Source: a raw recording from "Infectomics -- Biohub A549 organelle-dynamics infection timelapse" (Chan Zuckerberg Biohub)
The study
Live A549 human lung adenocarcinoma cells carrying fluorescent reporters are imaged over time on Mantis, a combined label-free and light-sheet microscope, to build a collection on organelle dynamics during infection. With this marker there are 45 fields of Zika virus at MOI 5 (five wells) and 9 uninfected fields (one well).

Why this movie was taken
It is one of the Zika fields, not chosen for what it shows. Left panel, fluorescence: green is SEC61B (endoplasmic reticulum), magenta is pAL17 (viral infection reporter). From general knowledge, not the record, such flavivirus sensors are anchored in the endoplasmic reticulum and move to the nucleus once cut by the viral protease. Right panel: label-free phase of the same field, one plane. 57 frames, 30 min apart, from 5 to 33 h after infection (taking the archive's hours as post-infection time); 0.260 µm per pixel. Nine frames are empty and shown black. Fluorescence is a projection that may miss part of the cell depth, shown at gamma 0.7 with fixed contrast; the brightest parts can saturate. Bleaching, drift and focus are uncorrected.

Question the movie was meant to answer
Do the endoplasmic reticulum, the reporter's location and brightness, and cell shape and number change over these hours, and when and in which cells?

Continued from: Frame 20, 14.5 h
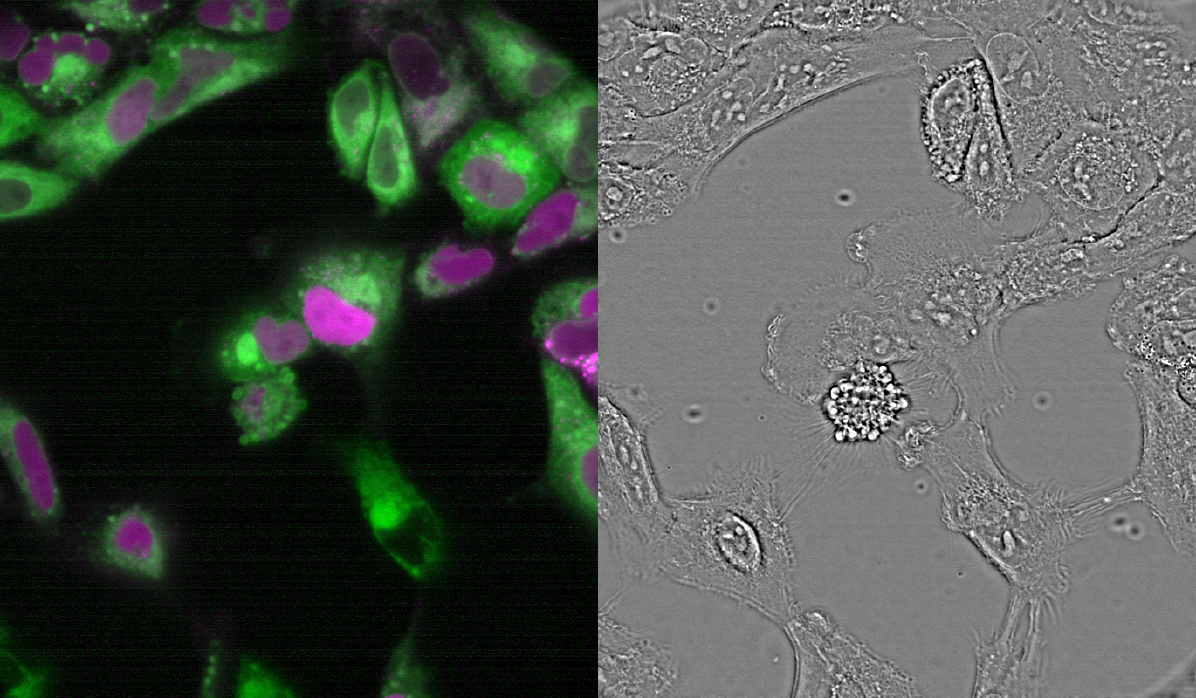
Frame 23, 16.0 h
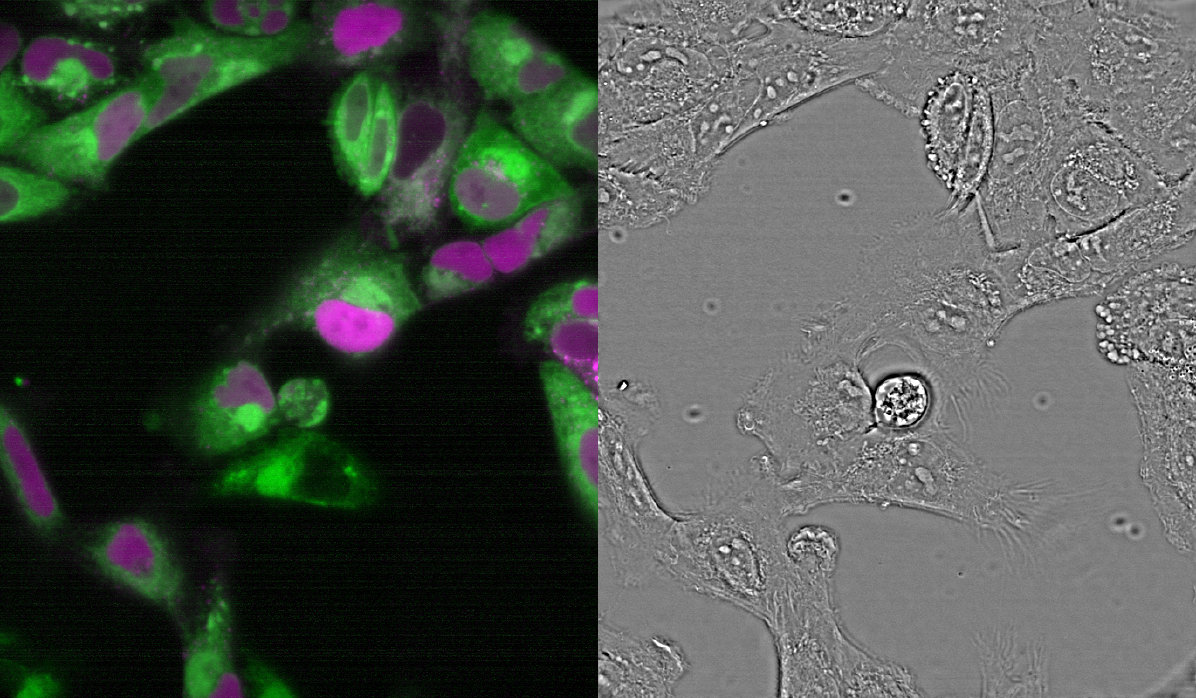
The mid-chain cell is now almost certainly dying, which rules out the mitotic blebbing I left open. Its many blebs become fewer and larger by 15.5 h, then it ends as a small, smooth-edged refractile ball with patchy SEC61B, no recognisable pAL17 nucleus and no daughters. Apoptosis remains the likely route, but its cause is unproven.

Its neighbours migrate and spread around the corpse with their dense ER masses intact, so those masses are no longer explained simply by cell contraction. SEC61B is also concentrated beside indented nuclei in the high-pAL17 central cell, the upper-right cell and the lobed upper-left cell. These cells also have pAL17 concentrated in their nuclei, nearly three times the cytoplasm in the first two and rising in the third. Uninfected cells of the same line show neither change, so Zika remodelling with protease cleavage is the best explanation, and SEC61B overexpression alone is unlikely.

At the right edge, a cell forms a cluster of rounded surface blebs by 16 h, an early stress candidate. The lower-left cell's nucleus becomes less refractile, suggesting that its stress was reversible.

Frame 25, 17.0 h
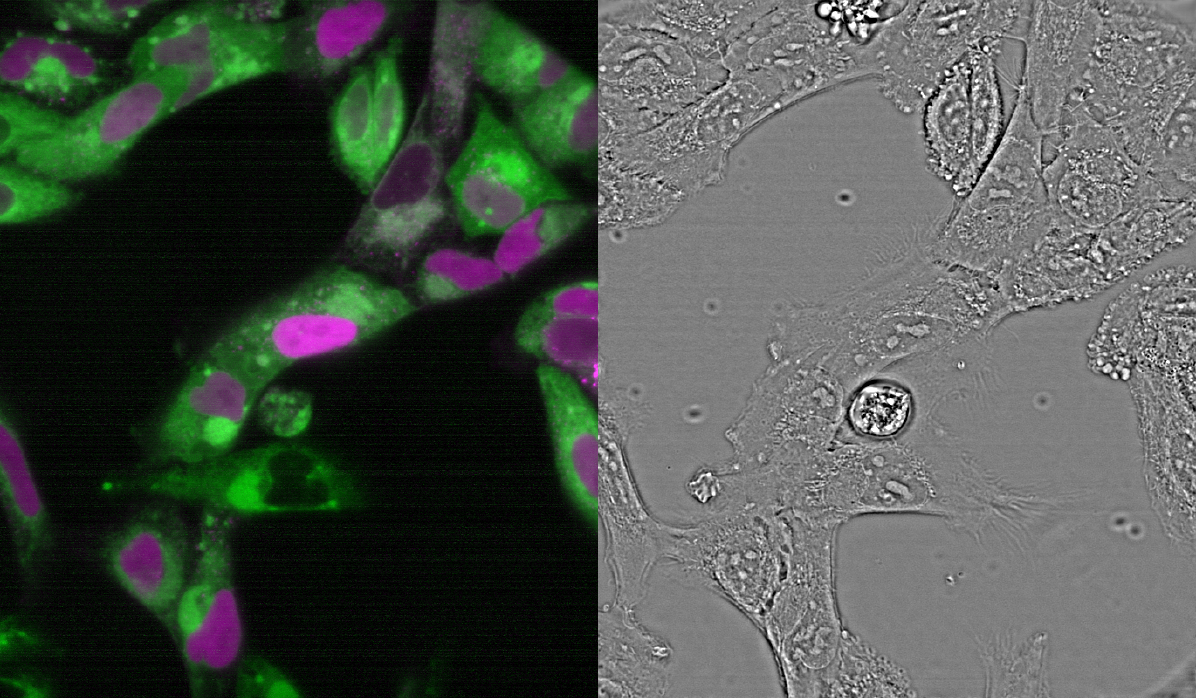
A second cell has probably begun to die, while the ER masses prove mobile rather than fixed. At the top edge, a cell with a several-part pAL17 nucleus at 16 h becomes a refractile cluster of blebs by 16.5 h. By 17 h its pAL17 nucleus is not visible in what remains in view. Early apoptosis fits, but blebbing mitosis remains possible, and its lobed nucleus could reflect an earlier division error rather than infection.

The high-pAL17 central cell stretches to meet its partner. Its nucleus flattens and its SEC61B mass spreads into the cytoplasm, yet its nuclear pAL17 stays about three times the cytoplasm, so loosening of the mass does not mean infection is absent. In other work Zika's ER clusters also move and merge before settling beside the nucleus (PMC10754076). The partner keeps its compact ER ball, with nuclear pAL17 also well over twice its cytoplasm. The SEC61B-rich cell below keeps its mass while extending a long process with an ER-containing, ruffled tip; it has no visible reporter to test.

The right-edge cell still blebs around bounded nuclei, suggesting stress rather than committed death. The corpse has not visibly been engulfed.

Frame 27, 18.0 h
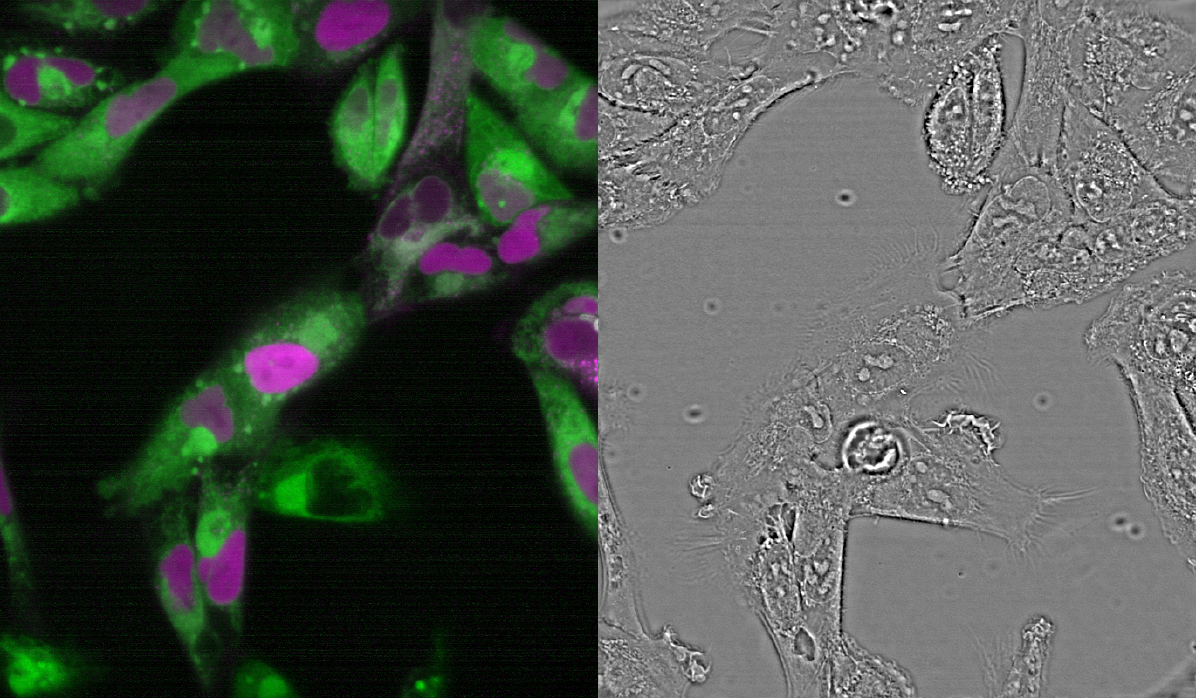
The dead mid-chain cell persists as an unengulfed corpse. Its patchy SEC61B disappears by 17.5 h while the refractile shell remains; either the corpse has become leaky or it has lifted out of the fluorescence depth, and the frames cannot separate these.

The SEC61B-rich cell beside it withdraws its long process and ruffles a new edge, yet its ER mass stays pressed against the nucleus. The low-pAL17 central cell likewise keeps its compact ER ball, with its reporter concentrated in the nucleus. These masses therefore outlast large shape changes, as a viral ER compartment would, though only stains for viral proteins could identify them.

Below the upper row, the cell with little SEC61B pulls back its lower lamella, and its nucleus goes from one elongated body to two apparent lobes. It never rounds up, so folding under contraction is likelier than division. It has no compact ER mass and its pAL17 is still slightly dimmer in the nucleus, so it does not yet look infected.

The right-edge cell loses its surface blebs by 18 h, confirming reversible stress. At the top edge the refractile cluster is cut by the field border, leaving round bodies, so its fate is unresolved.

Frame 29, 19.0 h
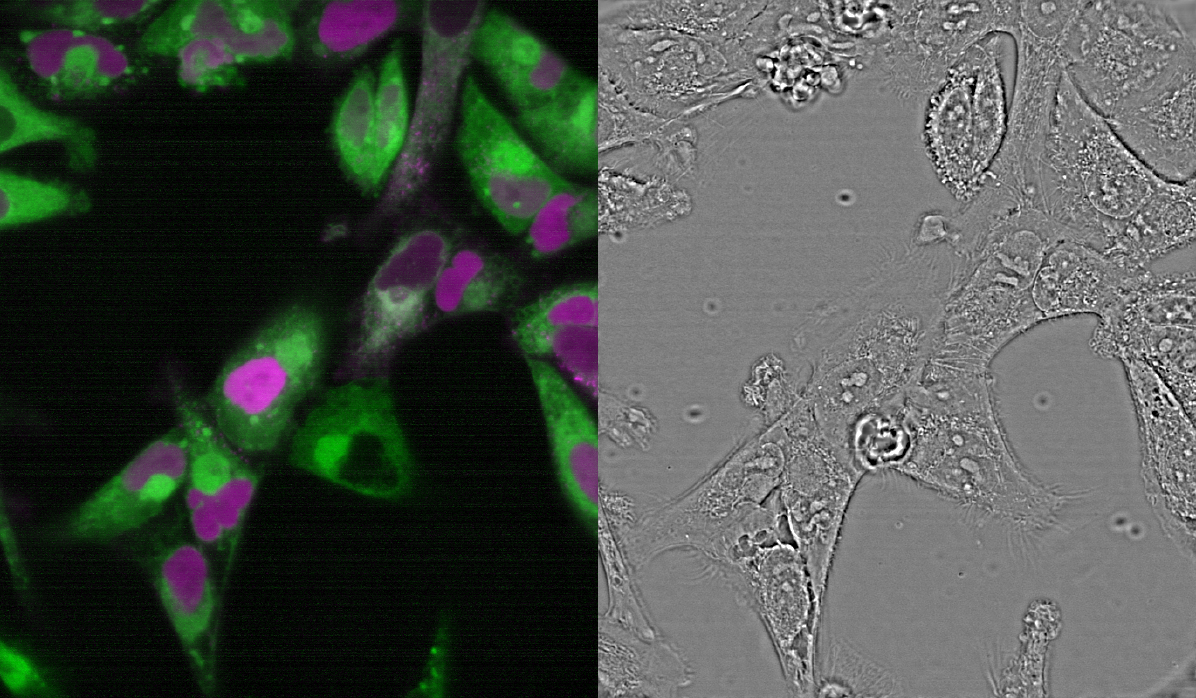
Another cell has abruptly entered a death-like state. The spread cell at the upper left, with its elongated pAL17-containing nucleus, is intact at 18.5 h; by 19 h it has left its place, and a refractile cluster of blebs beside the upper row is probably that cell, with patchy SEC61B and disrupted pAL17. Early apoptosis is likely, but blebbing mitosis is still possible. Its nuclear pAL17 had risen from about even with the cytoplasm at 12.5 h to two or three times it by 14.5 to 17 h, so it had probably been infected for hours.

The low-pAL17 central cell separates from its partner as a lower-chain cell extends between them. Its nucleus looks three-lobed at 18.5 h, then smooth and oval by 19 h, so the lobes were reversible folding. Its ER ball survives. The intruding cell also has an SEC61B ball against a newly lobed nucleus, with strong nuclear pAL17. An ER compartment may indent the nucleus, but migration squeezes nuclei too.

Below the upper row, the two apparent nuclear lobes become one body again, supporting folding rather than division.

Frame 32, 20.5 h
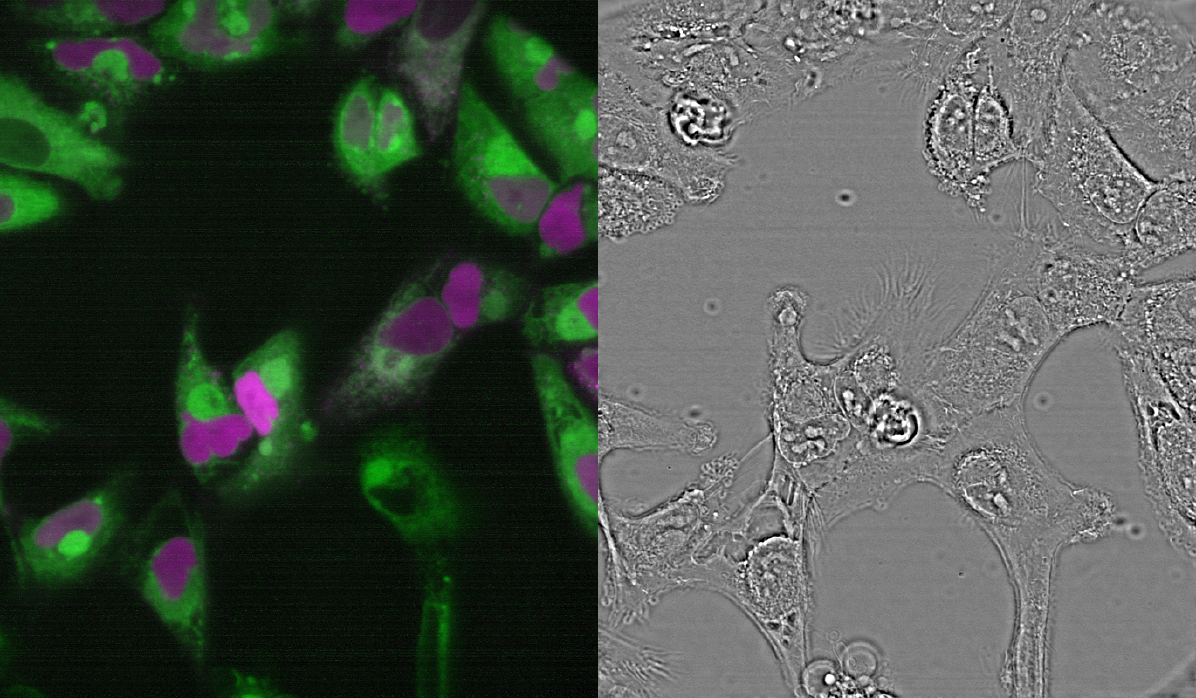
Another cell is probably dying at the bottom edge. A dense bleb cluster enters by 19.5 h and bears large, clear blisters by 20.5 h, suggesting membrane failure, although most of the cell is out of view.

The mid-chain corpse carries an SEC61B patch again from 19.5 h, and the patch moves with it, so the corpse had more likely left the fluorescence depth than leaked its contents. The upper refractile cluster compacts into a ball with an SEC61B fragment, no recognisable pAL17 nucleus and no divided daughters, favouring death.

ER masses outlast cell movement: the low-pAL17 central cell retreats with its compact ball, and the intruder's lobed nucleus wraps around a ring-like one. The high-pAL17 cell also has a distinct mass again while its nucleus narrows, probably through squeezing or rotation. In all three, nuclear pAL17 is now well over twice the cytoplasm, so ER remodelling goes with probable protease cleavage. A spread SEC61B-rich cell at the upper left makes a useful contrast: its faint pAL17 remains dimmer in the nucleus, and its ER remains a smooth mesh with no dense mass.

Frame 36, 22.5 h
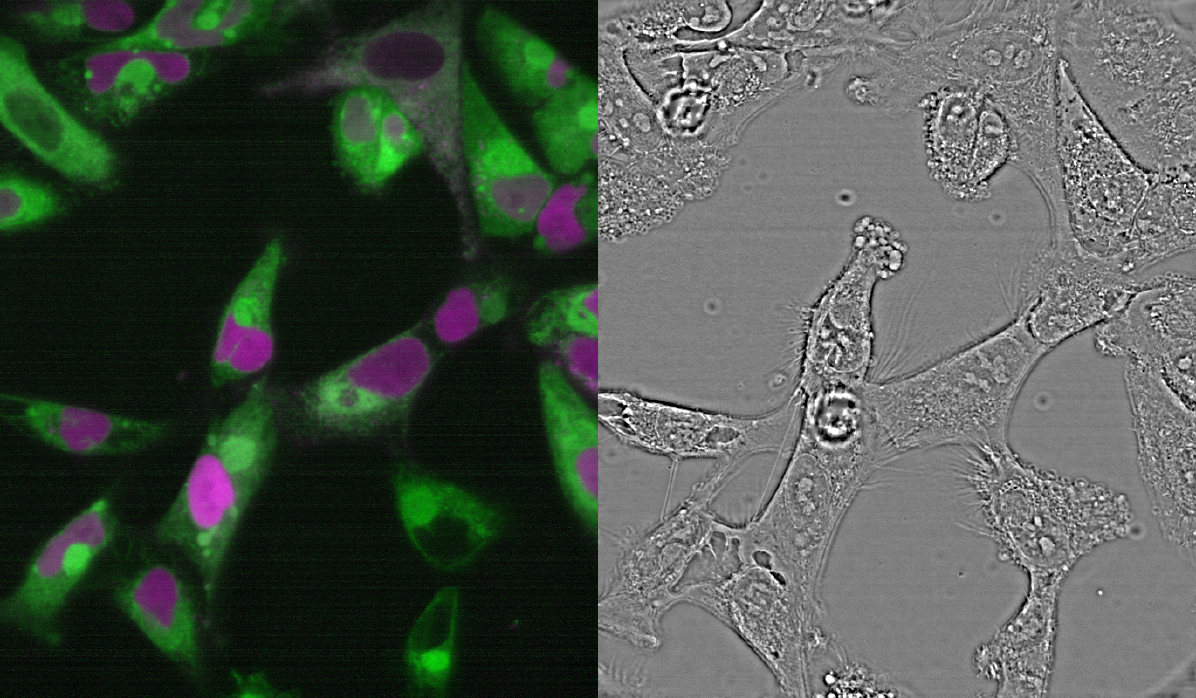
The crowded central cells pull apart, and their ER masses survive the change in shape. The high-pAL17 cell slides down past the intruder; once clear of it, its narrow nucleus becomes oval, supporting squeezing as the cause. It keeps its SEC61B mass, while several smaller round SEC61B bodies show more clearly around the nucleus, perhaps separate ER clusters or whorls.

The intruder's ring-like mass turns compact and irregular beside a still-cleft nucleus, so its architecture is not fixed. At 22.5 h its leading tip bears a cluster of blebs, not proof of death given earlier recovery. In the neighbouring pAL17-positive cell, an SEC61B ring with a dark core becomes clearer by 21.5 h; a viral compartment or a centrosome/Golgi region could explain it. This cell's pAL17, still dimmer in the nucleus at 19.5 h, becomes slightly brighter there by 21.5 h, so its ER change and its first reporter shift arrive together, hours after its neighbours.

The SEC61B-rich cell below retracts its lamella, leaving fibres, while a second cell with a dense ER ball moves up behind it. Both have almost no pAL17 anywhere, cytoplasm included, so they lack enough reporter to test for cleavage.

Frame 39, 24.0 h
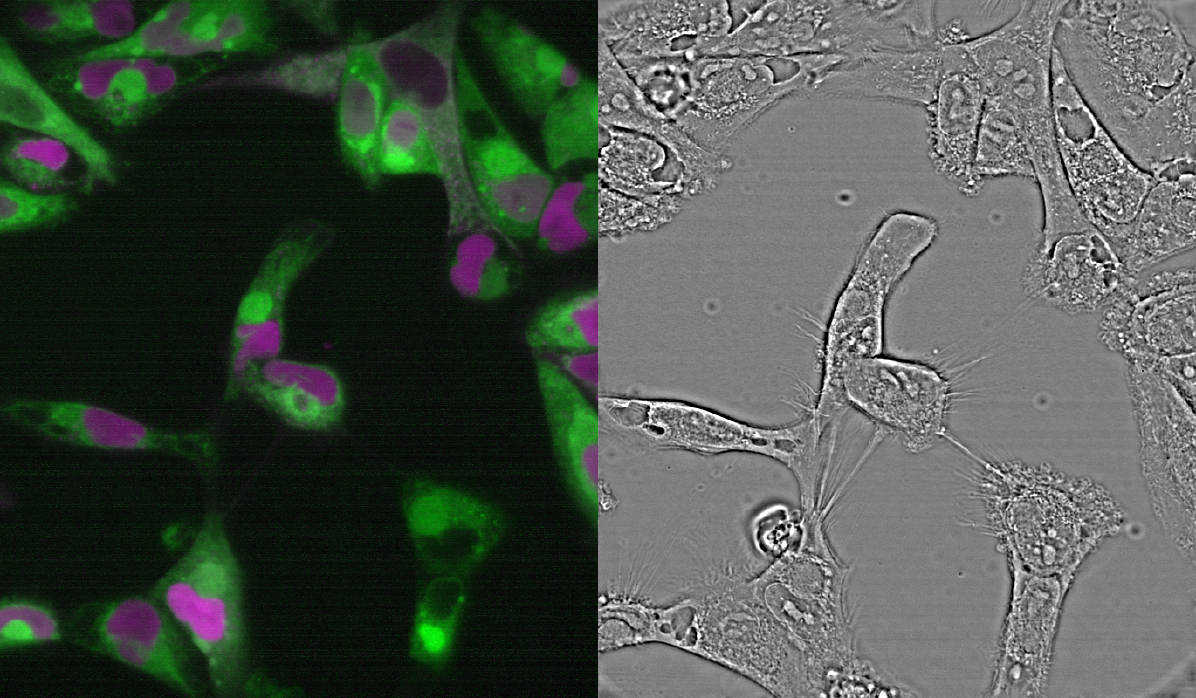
The central cells lose their attachment to each other and recoil, but their ER bodies survive. The neighbour with the SEC61B ring keeps a thin bridge to a cell on its right until 23.5 h; by 24 h the bridge has gone and it has snapped into a compact body with retraction fibres, its dark-cored ring intact. Release of actomyosin tension explains this without infection. The intruder, now pressed by that cell, shows a narrowed nucleus after being rounder at 23.5 h. Its tip blebs had already given way to a ruffled lamella by 23 h, so they were reversible, and its ER mass is again a round ball beside a nucleus with more than three times the pAL17 of its cytoplasm.

The high-pAL17 cell retreats with its ER mass while its nucleus becomes two-lobed, again probably folding.

More clear, vacuole-like spaces appear by 24 h, including an SEC61B-free one in the triangular upper-right cell. Zika-type vacuolation is possible, but gaps between cells could look alike. The two SEC61B-rich ER-ball cells remain without visible pAL17 in any compartment, so they still cannot report on infection.

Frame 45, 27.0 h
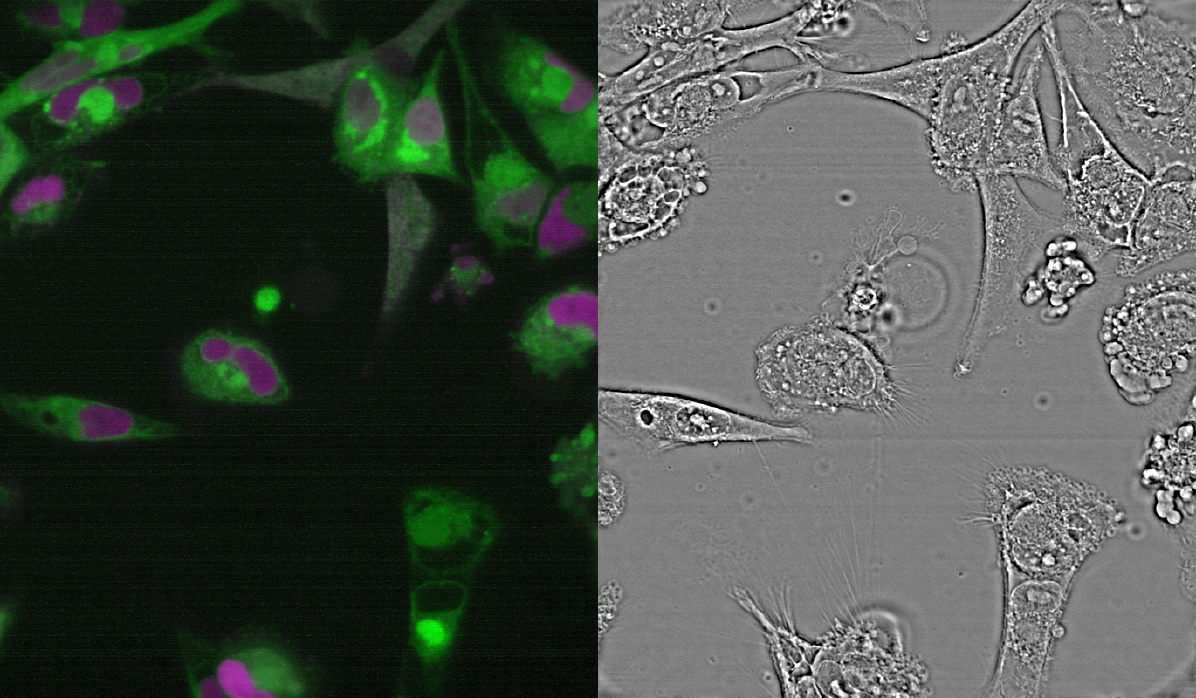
The cells are now dying more often, and one carrying a compact ER ball goes. The intruder is spread with a bounded nucleus at 24 h; by 24.5 h it is a cluster of blebs, and pAL17 sits in separate fragments by 25 h. By 26 h a thin-walled blister holds faint, diffuse pAL17, probably nuclear contents leaking as an apoptotic cell turns necrotic. Its SEC61B ball outlives the cell, suggesting tightly packed membrane or aggregate. This cell had carried strongly nuclear pAL17 since it moved in, so death follows hours of probable protease activity and Zika killing is plausible. In other work A549 cells begin rounding about 24 h after Zika infection (PMC9431523).

The pAL17-positive cell below the triangular cell rounds up at 25.5 h and breaks into blebs with scattered pAL17 by 26 h, resembling apoptosis. Another bleb cluster appears at the right edge.

Blebbing alone still does not predict death: the SEC61B-ring cell blebs until 26.5 h, then flattens with its nucleus now two-lobed. Its nuclear pAL17 has risen to over twice the cytoplasm by 26.5 h, a late but clear shift in a surviving cell. In the upper-left cell, vacuole-like spaces become extensive around an intact nucleus. The SEC61B-rich ER-ball cells survive.

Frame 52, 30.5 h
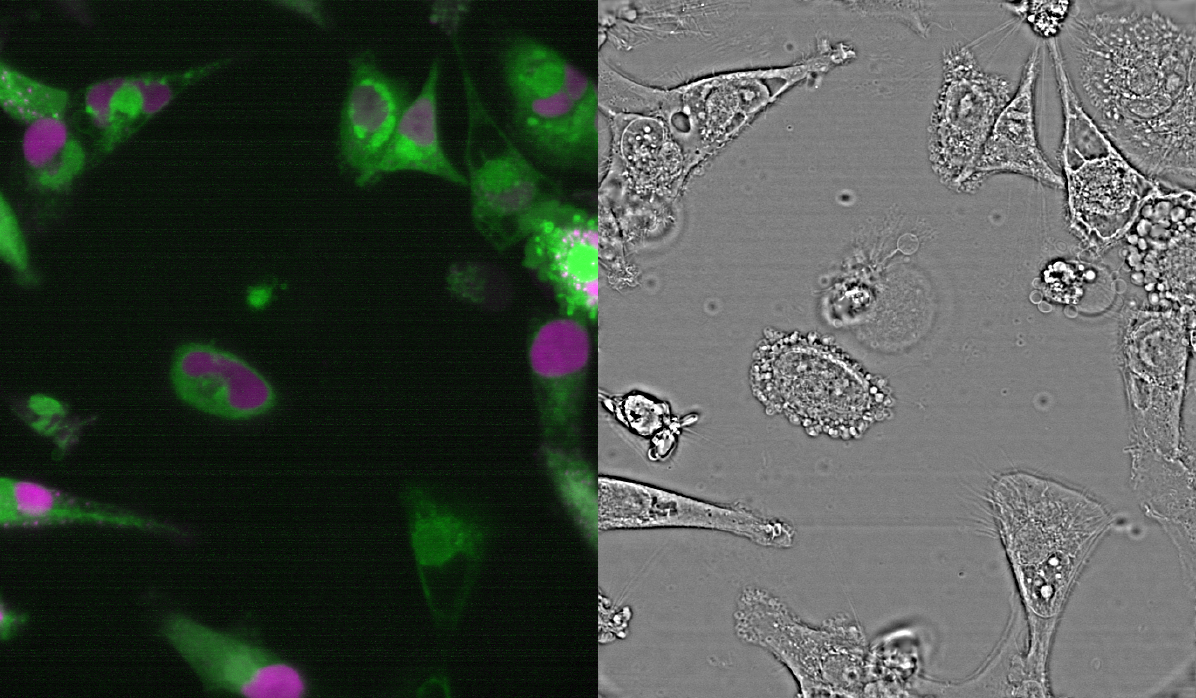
Cell loss continues, but several blebbing cells recover, so the stress here is often reversible. The pAL17-positive corpse below the triangular cell merges its blebs into a ball by 28 h, then swells a blister filled with faint, diffuse pAL17 by 29 h. Like the intruder, it probably passes from apoptosis to secondary necrosis. The intruder's SEC61B ball shrinks and fragments, so it is not permanently stable.

The low-SEC61B cell loses its long arms between 29 and 29.5 h; a bleb cluster at the top edge by 30 h may be that cell. At the right edge, a cluster with extremely bright SEC61B and pAL17 puncta appears at 30.5 h, but rounding or arrival of a high expresser could explain that brightness.

A blebbing neighbour there re-spreads, and the vacuolated upper-left cell flattens with an intact nucleus, weakening vacuolation as a commitment to death. The former SEC61B-ring cell blebs again, its two nuclear lobes now visibly joined.

The SEC61B-rich ER-ball cell remaining in view keeps its mass but expresses too little pAL17 to report cleavage. Where the reporter is readable in surviving cells, it is now mostly nuclear.

